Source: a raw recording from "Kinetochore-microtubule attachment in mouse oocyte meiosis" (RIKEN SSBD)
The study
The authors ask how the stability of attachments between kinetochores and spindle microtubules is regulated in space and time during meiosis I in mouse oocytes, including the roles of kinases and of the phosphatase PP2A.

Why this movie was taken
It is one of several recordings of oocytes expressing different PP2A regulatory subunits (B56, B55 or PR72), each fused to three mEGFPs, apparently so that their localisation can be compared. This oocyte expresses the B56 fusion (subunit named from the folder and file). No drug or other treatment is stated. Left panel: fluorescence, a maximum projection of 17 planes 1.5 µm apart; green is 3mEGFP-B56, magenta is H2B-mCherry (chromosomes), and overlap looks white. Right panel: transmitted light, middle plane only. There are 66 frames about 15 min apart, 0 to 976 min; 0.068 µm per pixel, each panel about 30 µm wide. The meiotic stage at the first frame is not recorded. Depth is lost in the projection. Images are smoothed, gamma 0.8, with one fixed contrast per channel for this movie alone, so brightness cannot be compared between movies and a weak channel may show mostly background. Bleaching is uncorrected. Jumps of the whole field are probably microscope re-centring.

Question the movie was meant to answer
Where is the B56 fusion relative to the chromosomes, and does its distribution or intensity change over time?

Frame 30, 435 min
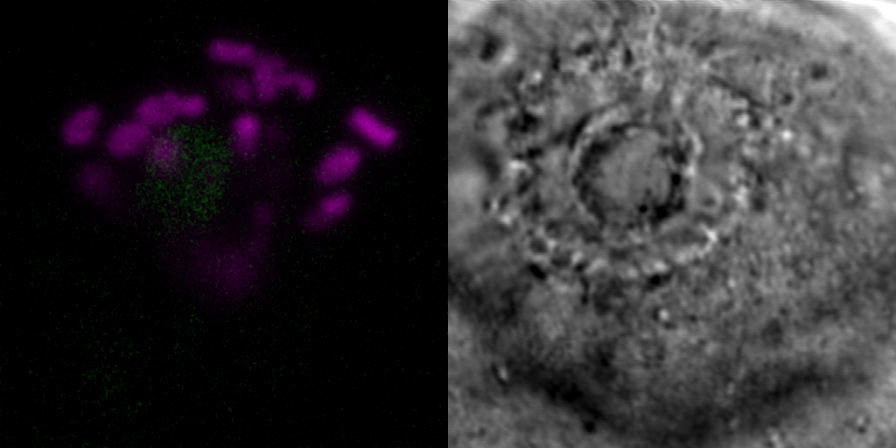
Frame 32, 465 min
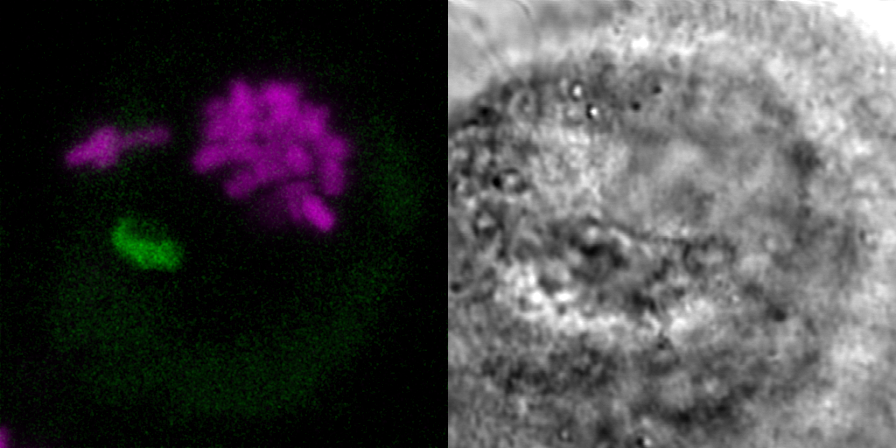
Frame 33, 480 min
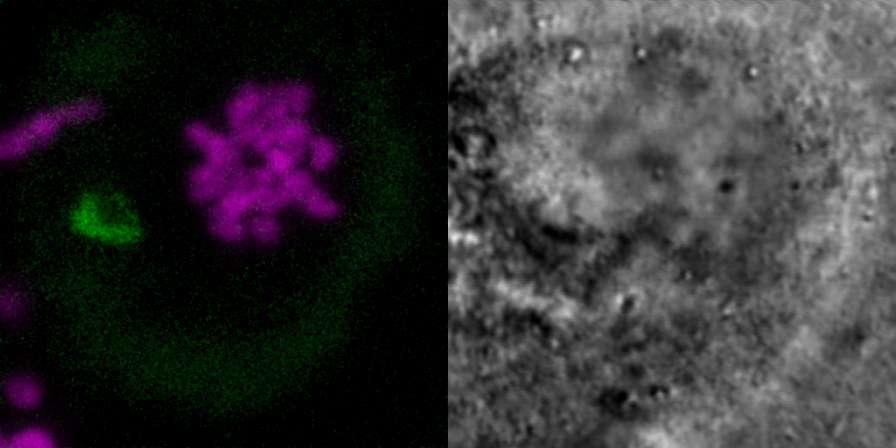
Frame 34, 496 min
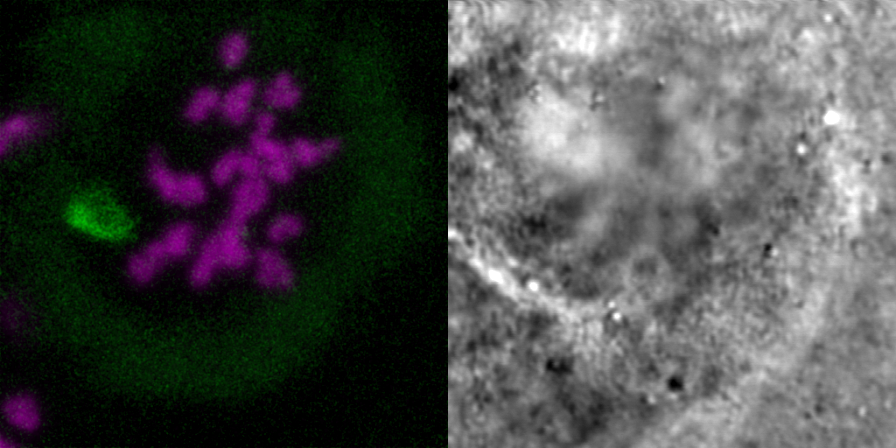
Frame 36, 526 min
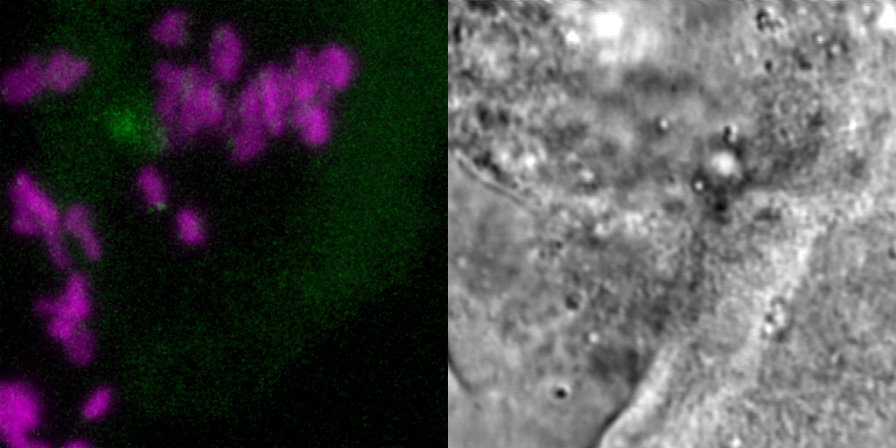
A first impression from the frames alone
B56 builds a cup-shaped body at the presumed midzone or midbody that outshines its kinetochore signal. Seen: a diffuse patch at 435 min condenses into a curved band by 450-465 min, a cup at 480 min and a filled body at 496 min, then disperses to haze by about 571 min. It is the brightest, most compact B56 structure of the movie and appears after B56 leaves the chromosomes. Established: the mouse oocyte midbody has a ring and a cap (PMC10602078), and PP2A-B56 acts at anaphase midzones elsewhere (PMC7108865, PMC7787666). Inference: part of the B56 released from chromosomes may be redirected to midzone proteins, and dispersal might relate to abscission or midzone disassembly. The cup could be the cap seen from the side, which would be a new place for B56.

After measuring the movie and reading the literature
Phosphatase subunit B56 gathers where polar body pinches off
In two mouse oocytes, a tagged phosphatase subunit (B56) fades from the chromosomes as the first polar body forms and then gathers briefly in a cup-shaped body at or near the narrowing bridge between the two cells.

No midbody marker, tag-only control, binding-dead B56 or z-stack is available, so the identity of this body and how B56 gets there are untested. What can be tested holds up: a compact B56 body appears after anaphase I in 2 of 2 oocytes whose meiosis-I kinetochore B56 is measurable, 2 of 4 B56 oocytes opened. The other two fail the kinetochore control, so their lack of a body says little. One B55 oocyte has none, a weak negative; the PR72 oocyte never divided.

In the main movie B56 fades from the chromosomes, a faint disc appears at 435 min, and a crescent, a hollow cup and a rimmed oval follow until 496 min; it is lost as haze by 571 min. It is free of H2B at 450-496 min and unsaturated. It exceeds chromosome signal at frames 31-36, but its peak is only 1.15 times the best meiosis-I kinetochores and lies below those of meiosis II, so the 'brightest structure of the movie' claim fails.

Position supports a bridge: at 435 min the disc fills a dark ring about 3 µm in radius in transmitted light, most simply the constriction seen end-on. This is one frame of one oocyte, and the ring comes from one plane while green is a projection. In L21 the body sits at the end of a furrow-like line beside the second chromatin mass, and is also hollow. Projection could distort shape and depth, and part of the first condensation and of the chromosomal minimum is depth, but it could not create the body.

The best explanation is the midzone or midbody (about 85%). The cap is less certain (about 40%). The mouse MKLP1 cap is complete about 60 min after anaphase onset and gone by 140, near the B56 timing. Against it, MKLP1 starts at anaphase onset and persists in the remnant, whereas B56 shows only haze early and then vanishes; at 511-556 min the fading body lies against oocyte chromosomes in projection; and the cup's direction could not be assigned.

The nearest paper opened places a B56 isoform with Cyk4 at the HeLa midbody; worm oocytes send B56 to the central spindle. New here is the mouse-oocyte case with its shape and timing. The source abstract speaks only of kinetochores; its paper and Figure S3A could not be read. Open-paper searches found no report of this. Redirection of the chromosomal pool and any abscission link remain conjecture. Imaging with MKLP1 and a tag-only control would decide.

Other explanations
1. Midzone microtubule remnant or whole midbody rather than the cap (about 45%, a variant inside the main explanation). For: filled oval at frame 34, no marker. Against: hollow shape in 2 of 2 oocytes.
2. Tag or overexpression trapping at the bridge, independent of B56 (about 10-15%). For: no 3mEGFP-alone control; B55 is only 0 of 1, without a positive control. Against: 8-30x (frames 31-33) and 5x (34) the frame's 90th-percentile cytoplasm, and the hollow shape.
3. Debris, autofluorescence or an aggregate near the furrow (about 5%). For: compact and bright, unexamined spectrally. Against: same stage and shape in two oocytes, fades over 1-2 h.
4. Projection, depth or display artefact creating the body (under 2%). Summing depth can place a body from another plane over the ring, since transmitted light is the middle plane only, and can turn a ring, shell or sheet into a cup. It cannot create a compact signal. The change in size from frame 30 to 31 may be depth or viewing angle.

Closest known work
NEAREST, PMC5586252 (opened): PP2A A, C and B'gamma1 (a B56) at the midbody dark zone and bulge in HeLa, with Cyk4/RACGAP1; phosphorylated Cyk4 binds it. Same: B56 at a midbody. Left as new: a similar body in mouse oocyte meiosis I, its cup shape and its time course.
PMC7787666 (opened): C. elegans oocytes; PPTR-1/2 on the anaphase I central spindle, PAA-1 gone by late anaphase, recruitment through BUB-1. Same: relocation in female meiosis I. Differs: worm; no midbody or cup in the passages read.
PMC10654508 (opened): mouse meiotic midbody with a transient MKLP1/RACGAP cap. Same: place, shape, approximate timing. Differs: no B56 in the passages read.
PMC7108865 (opened): KIF4A binding; cites Bastos 2014 (not opened) for PP2A-B56 at the anaphase central spindle.
PMC12357305 (opened): review suggesting B56 is redirected from BubR1 to KIF4A in anaphase.
PMC6398977 (opened): search words matched only references.
PMC7072534 (opened): meiosis I review; passages concern kinetochores.
PMC10602078, cited by the first reader: not opened.

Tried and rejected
- Automatic off-chromosome blob search: isolates main frames 31-37 (ratio to cytoplasm 29.5, 8.0, 7.6, 5.3, 3.7, 2.7, 2.3) and L21 31-33 (7.7, 9.3, 8.8). L2, L3 and B55 give at most about 2.4 in the visible output, which was cut before the end of B55 and PR72. It is not perfectly specific: late main and L21 frames (up to 5.4) also score, apparently from chromosome edges.
- L2/L3 as negatives: rejected, positive control fails.
- B55 as a clean negative: rejected, no positive control and the bridge may have left the field or stack.
- Cup orientation from brightness offset (no more than about 0.2 µm, 0.27 µm at the diffuse frame 30): rejected as too small and depth-confounded.
- Peaks listed for frames 39 on in a check are chromosome edges.
- Correction to my first draft: the ring fit (50 px, 3.4 µm) lay within its search range and agrees with the radial profile.

